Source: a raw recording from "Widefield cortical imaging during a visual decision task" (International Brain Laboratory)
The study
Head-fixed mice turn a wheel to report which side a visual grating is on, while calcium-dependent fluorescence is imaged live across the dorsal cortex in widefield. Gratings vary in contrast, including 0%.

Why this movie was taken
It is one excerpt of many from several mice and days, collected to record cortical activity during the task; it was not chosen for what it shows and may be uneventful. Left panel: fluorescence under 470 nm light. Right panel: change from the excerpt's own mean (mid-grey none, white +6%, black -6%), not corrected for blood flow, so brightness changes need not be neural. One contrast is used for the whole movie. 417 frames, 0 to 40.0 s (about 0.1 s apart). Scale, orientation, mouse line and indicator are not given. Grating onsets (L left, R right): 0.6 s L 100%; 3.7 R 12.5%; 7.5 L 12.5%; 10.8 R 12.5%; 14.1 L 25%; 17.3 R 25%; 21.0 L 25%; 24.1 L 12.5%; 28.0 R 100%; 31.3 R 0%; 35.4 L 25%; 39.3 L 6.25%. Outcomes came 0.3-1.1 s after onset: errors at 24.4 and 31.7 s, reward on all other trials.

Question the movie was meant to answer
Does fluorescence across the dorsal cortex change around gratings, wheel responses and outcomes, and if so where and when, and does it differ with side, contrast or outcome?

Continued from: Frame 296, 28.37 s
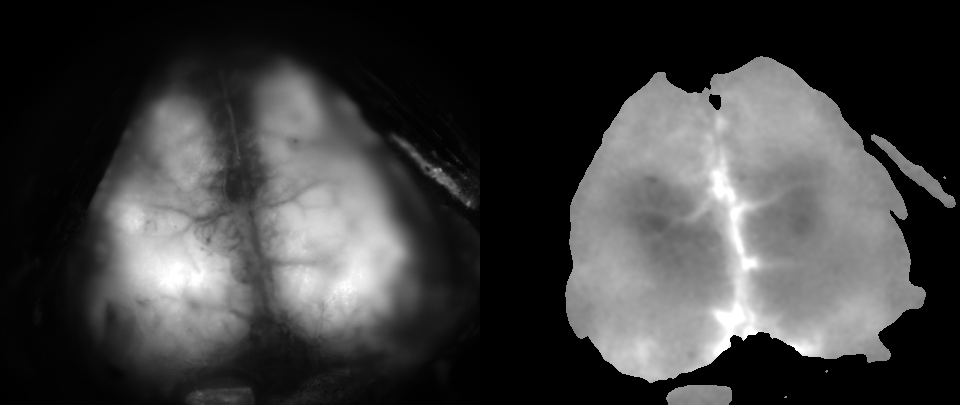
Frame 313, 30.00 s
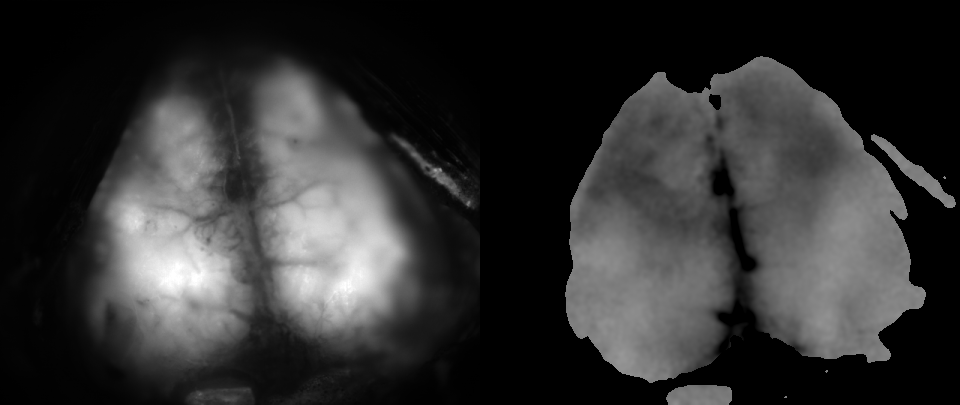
Sensorimotor cortex passes through its ninth activation and into a new dip, and visual cortex continues its most side-appropriate signal so far. Around the reward at 28.5 s, fronto-lateral cortex brightens on both sides, clearly by 28.65 s. Activity spreads medially by 28.94 s, stronger in the hemisphere on the right, where about 3% remains at 29.23 s. The sinus flare has largely collapsed by 28.94 s and the sinus is dark by 29.23 s, so the remaining patches are probably neural.

Posterolateral cortex is bright on both sides at 28.65 s, but by 28.85-29.04 s it stays about 3% above the mean only in the hemisphere on the left and below 1% in the other, fading after 29.42 s. This is opposite the full-contrast right grating if the image is not mirrored. A visual response is plausible, outlasting the flare, though this is one trial and movement feedback could shape it.

By 30.00 s paired dips cover the fronto-lateral areas active 1.1-1.3 s earlier, fitting delayed blood inflow, while the widening dark sinus suggests venous filling or displacement. Falling activity could add to the dips.

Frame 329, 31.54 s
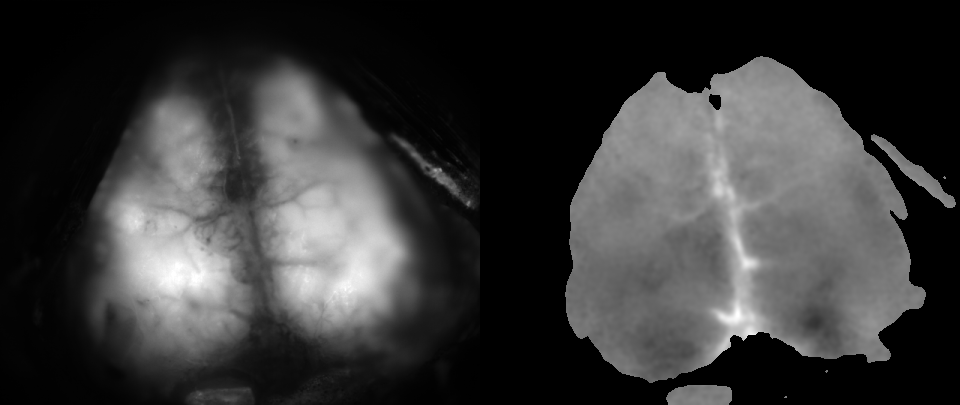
Sensorimotor cortex leaves its post-reward dip abruptly, sinks back part-way, and is slightly below its mean as the 0% trial begins, while visual cortex goes through a dip of its own. The paired dips deepen until 30.5 s, then are almost gone by 30.77 s, when the sinus has swung from dark to a flare along with its branches. Blood drained through relaxing arterioles would be slow to do this, so movement-related blood displacement probably contributes. No task event occurs then. When the sinus darkens again at 30.96 s the medial areas are back near 2% below the mean, so much of the apparent recovery was shared with the sinus.

Posterolateral, probably visual, cortex darkens on both sides by 30.48 s, first more in the hemisphere on the left, whose signal had outlasted the other's at 29 s. Delayed blood inflow after that activity fits; falling activity is also possible. At 31.54 s a dip of about 2% remains on both sides.

A zero-contrast stimulus should not drive visual cortex, and none brightens by 0.24 s after onset. The sinus nevertheless flares again before the error at 31.7 s, so neither visual contrast nor outcome is needed; a wheel turn could be the cause. Sensorimotor patches have not yet formed.

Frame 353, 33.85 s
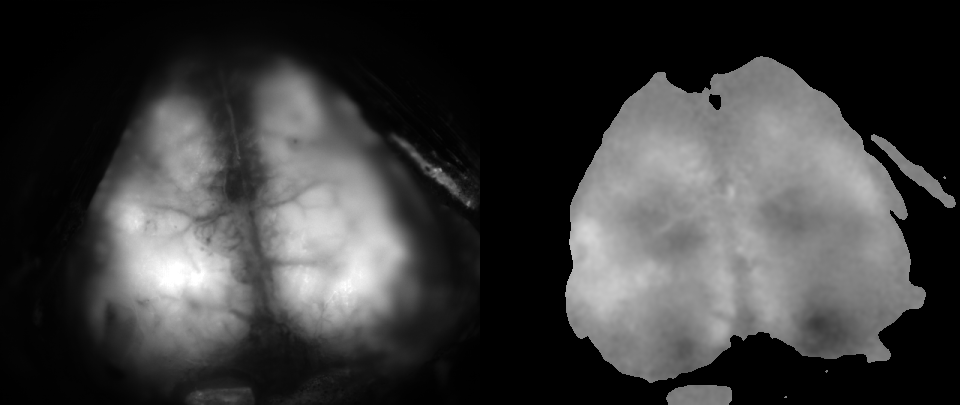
Sensorimotor cortex again gives only a brief response around an error, then quiets while retrosplenial and lateral cortex probably become active. Fronto-lateral cortex is bright on both sides at 31.92 s, more in the hemisphere on the right, and is near the mean by 32.31 s; the medial areas exceed 1% for only about 0.3 s. This repeats the first error (24.4 s), fitting a wheel turn without reward licking, though two trials cannot prove an outcome effect.

The medial areas dip anyway, from 32.31 s in the hemisphere on the right and on both sides by 32.69 s. Little medial activation was seen just before, so blood inflow following local activity explains this dip poorly; quieting is likelier.

Paired strips flanking the midline, probably retrosplenial cortex, stand out by 33.08 s and strengthen by 33.46 s, while posterolateral, probably visual, cortex dips on both sides. A lateral area of the hemisphere on the left, ahead of visual cortex and possibly in whisker areas, then brightens from 33.3 s to about 3% at 33.65-33.85 s, as the medial dips fade and fronto-lateral cortex recovers. Visual cortex on that side is back at its mean by 33.85 s, before the other. No grating or outcome occurs then, so whisking, posture or arousal could drive this.

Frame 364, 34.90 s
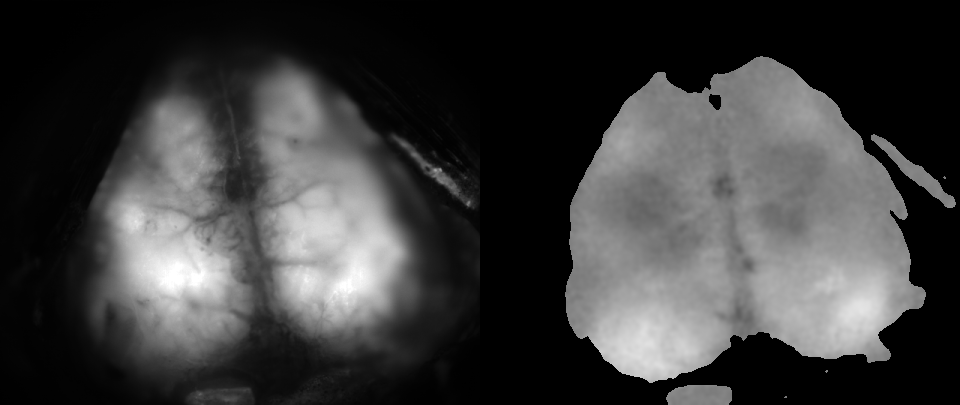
Visual cortex probably switches from its dip to strong bilateral activity without any new stimulus. The posterior dips shrink by 34.23 s, when the hemisphere on the left begins to brighten. That side is strongly bright by 34.42 s, and the other follows by 34.52-34.71 s, ending with a lateral focus at 34.90 s. The left grating comes only at 35.4 s, so spontaneous activity, anticipation or an arousal change is likelier. This shows that posterior brightening alone cannot identify a visual response, further weakening the tentative readings after earlier gratings.

The sinus is dark at 34.04 s, near its mean at 34.42-34.52 s, and dark again at 34.71 s. Posterior activity persists through this swing, which favours neural calcium over a shared blood or pressure change.

Medial sensorimotor cortex stays dim throughout, and by 34.71-34.90 s the dips broaden fronto-laterally, especially in the hemisphere on the left. The earlier brightening of the lateral margins has faded. Such sensorimotor quiet would fit holding the wheel still before the grating, so visual and sensorimotor cortex now change in opposite directions.

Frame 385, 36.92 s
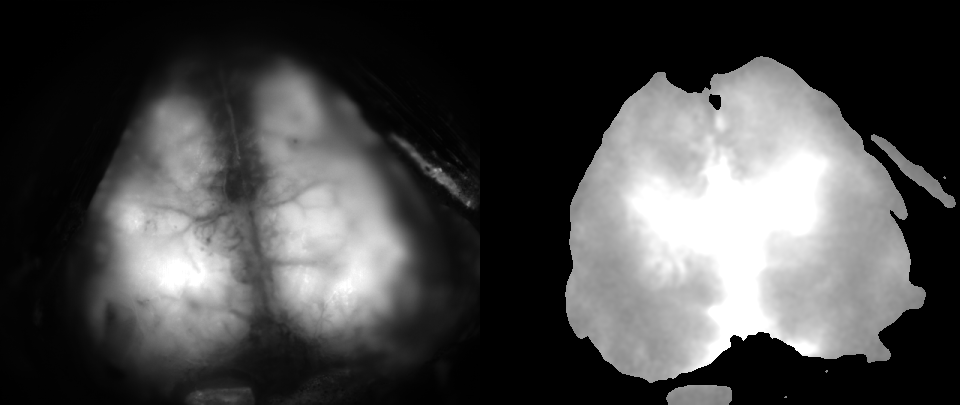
Visual cortex, already active before the left grating, brightens further around its onset, then hands over to a strong sensorimotor activation. Posterolateral cortex eases slightly at 35.19 s. The hemisphere on the right then climbs from 3.5% to 5% by 35.38 s, just before the grating at 35.4 s, and the other hemisphere follows by 35.48 s; both saturate by 35.77 s. The sinus is still darker than its mean through 35.58 s, so the rise does not need a flare and is probably neural. The hemisphere on the right is opposite the grating if the image is not mirrored, but its lead began before onset, so a visual response cannot be separated from ongoing bilateral activity.

Fronto-lateral cortex is active by 35.96 s, and both medial sensorimotor areas saturate by 36.25 s, around the reward at 35.9 s, while posterior cortex falls and reaches its mean by 36.54 s. Wheel turning and licking are likely drivers.

The sinus saturates from 35.8 to 36.35 s, is dark at 36.54 s and saturates again at 36.92 s, probably with repeated movement or pressure swings. The patches survive the dark phase, stronger in the hemisphere on the right, which favours neural calcium; their apparent joining across the midline is largely vascular.

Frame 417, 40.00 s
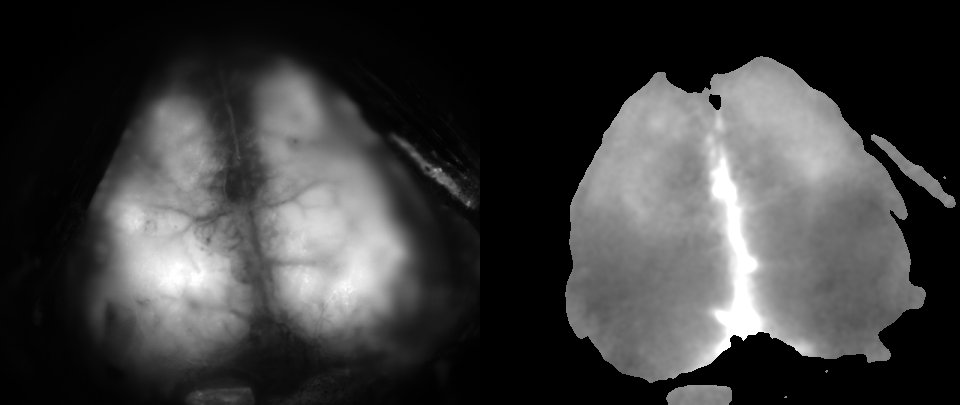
Sensorimotor cortex ends its ninth post-reward activation, dips, and starts another as the final trial begins. Both medial patches remain bright at 37.40 s as the sinus flare fades, then fall with it to near the mean by 37.69 s, so neural calcium and blood displacement are hard to separate here. Dips appear fronto-laterally by 37.98 s and are deepest at 38.27 s, about 1 s after the patches were saturated. They then centre by 38.94 s on the former patch in the hemisphere on the right. The deeper dip on the more active side fits delayed blood inflow, though quieting before the grating could add to it.

The dip is already lifting at 39.52 s, 0.2 s after the faint left grating. By 40.00 s, just after the reward at 39.8 s, fronto-lateral cortex is active on both sides and the sinus has swung from near its mean to saturated, probably with wheel movement. Posterolateral, probably visual, cortex falls below the mean on both sides, so no response to this grating is evident.

Across the excerpt, bilateral activity around responses recurs most reliably. Medial activity was shorter after both errors than after the nine earlier rewards; effects of side and contrast remain unresolved.

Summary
Calcium in cortical neurons drives the fluorescence, but blood and tissue movement alter it too. Sensorimotor cortex on both sides cycled between quiet and active states. It was dim before the first grating (0.00 s), and fronto-lateral areas brightened around each response (11.6, 18.08, 28.65 s), usually starting before the outcome. Medial areas, probably limb cortex, followed within 0.3 s and stayed active after rewards (12.3, 15.4-16.0, 36.3-37.3 s). Wheel turning and licking are the likely drivers, though neither is visible. Dips usually followed within 1-2 s, often along the same path (13.08-13.94, 19.81-20.19, 30.00 s), probably mixing delayed blood inflow with falling activity. Medial areas also activated without a new grating or reward (26.73-27.02 s).

Posterolateral, probably visual, cortex changed partly independently and mostly on both sides together. It brightened after one grating (3.75-4.6 s), without any (22.8-22.9 s) or before one (34.4-34.9 s), and dipped around 16.8, 30.5-31.5 and 33.3 s. The midline sinus flared soon after every grating and at other times turned dark (30.00 s). It contains no neurons, so these swings are probably blood displacement or brain motion. Cortex, bone and hardware shift together minutely with the flares, which supports body movement.

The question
Partly answered. Fluorescence clearly changes around responses: bilateral sensorimotor areas brighten within about 1 s of gratings (1.54, 11.63, 15.38, 18.08, 36.25 s), and many patches persist while the sinus is dark, which supports a neural part. The early part usually precedes reward, so it cannot be a reward response; related mice turning a wheel show widespread bilateral activity before movement (PMC8324299).

Outcome probably matters. Medial areas stayed more than 1% above the mean for 0.8-1.4 s after the first nine rewards but only 0.3 s after each error (24.4, 31.7 s). In two other excerpts from this mouse five of six errors were also followed by shorter medial activity than any reward. Licking is a likely reason.

Visual responses to side and contrast are unresolved. Posterior cortex rose on both sides soon after 8 of 12 gratings, more often than at random times, but often from before onset and with no average advantage opposite the grating. The best single candidate follows the full-contrast right grating: the hemisphere on the left rises by 28.27 s while the sinus is dark, and stays bright alone at 28.85-29.04 s. The 0% grating gave none, but one trial of each proves little. Ongoing bilateral activity in such tasks can exceed one-sided visual responses on single trials (PMC6510533).

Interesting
1. Sinus flares begin 0.2-0.7 s after every grating, from 0.4 s before to just after the outcome, even at 0% contrast, but also occur without a grating (26.83, 30.77 s); dark phases can last 1-2 s and end abruptly (12.3-14.5 s). Movement may alter venous pressure or brain position. I am confident of the pattern, less of the cause. Wheel and body video, 405 nm imaging and motion tracking in depth could test it.

2. Posterior cortex brightens on both sides at 34.4-34.9 s while sensorimotor cortex dims, before a grating and without a sinus flare or visible head shift. This could be anticipation, arousal or spontaneous activity; bilateral fluctuations without obvious movement are known before such stimuli (PMC6510533). Confidence is moderate that it is neural, low about its meaning. Pupil recordings and randomised or omitted stimuli would help separate these.

3. Medial activity is sustained after reward and cut short after errors. Licking, paw use or reward itself could sustain it. Confidence in the difference is moderate, low about its cause, because medial activation also occurred without reward (26.83 s). Many blood-corrected trials aligned to licks, including omitted rewards, would test it.

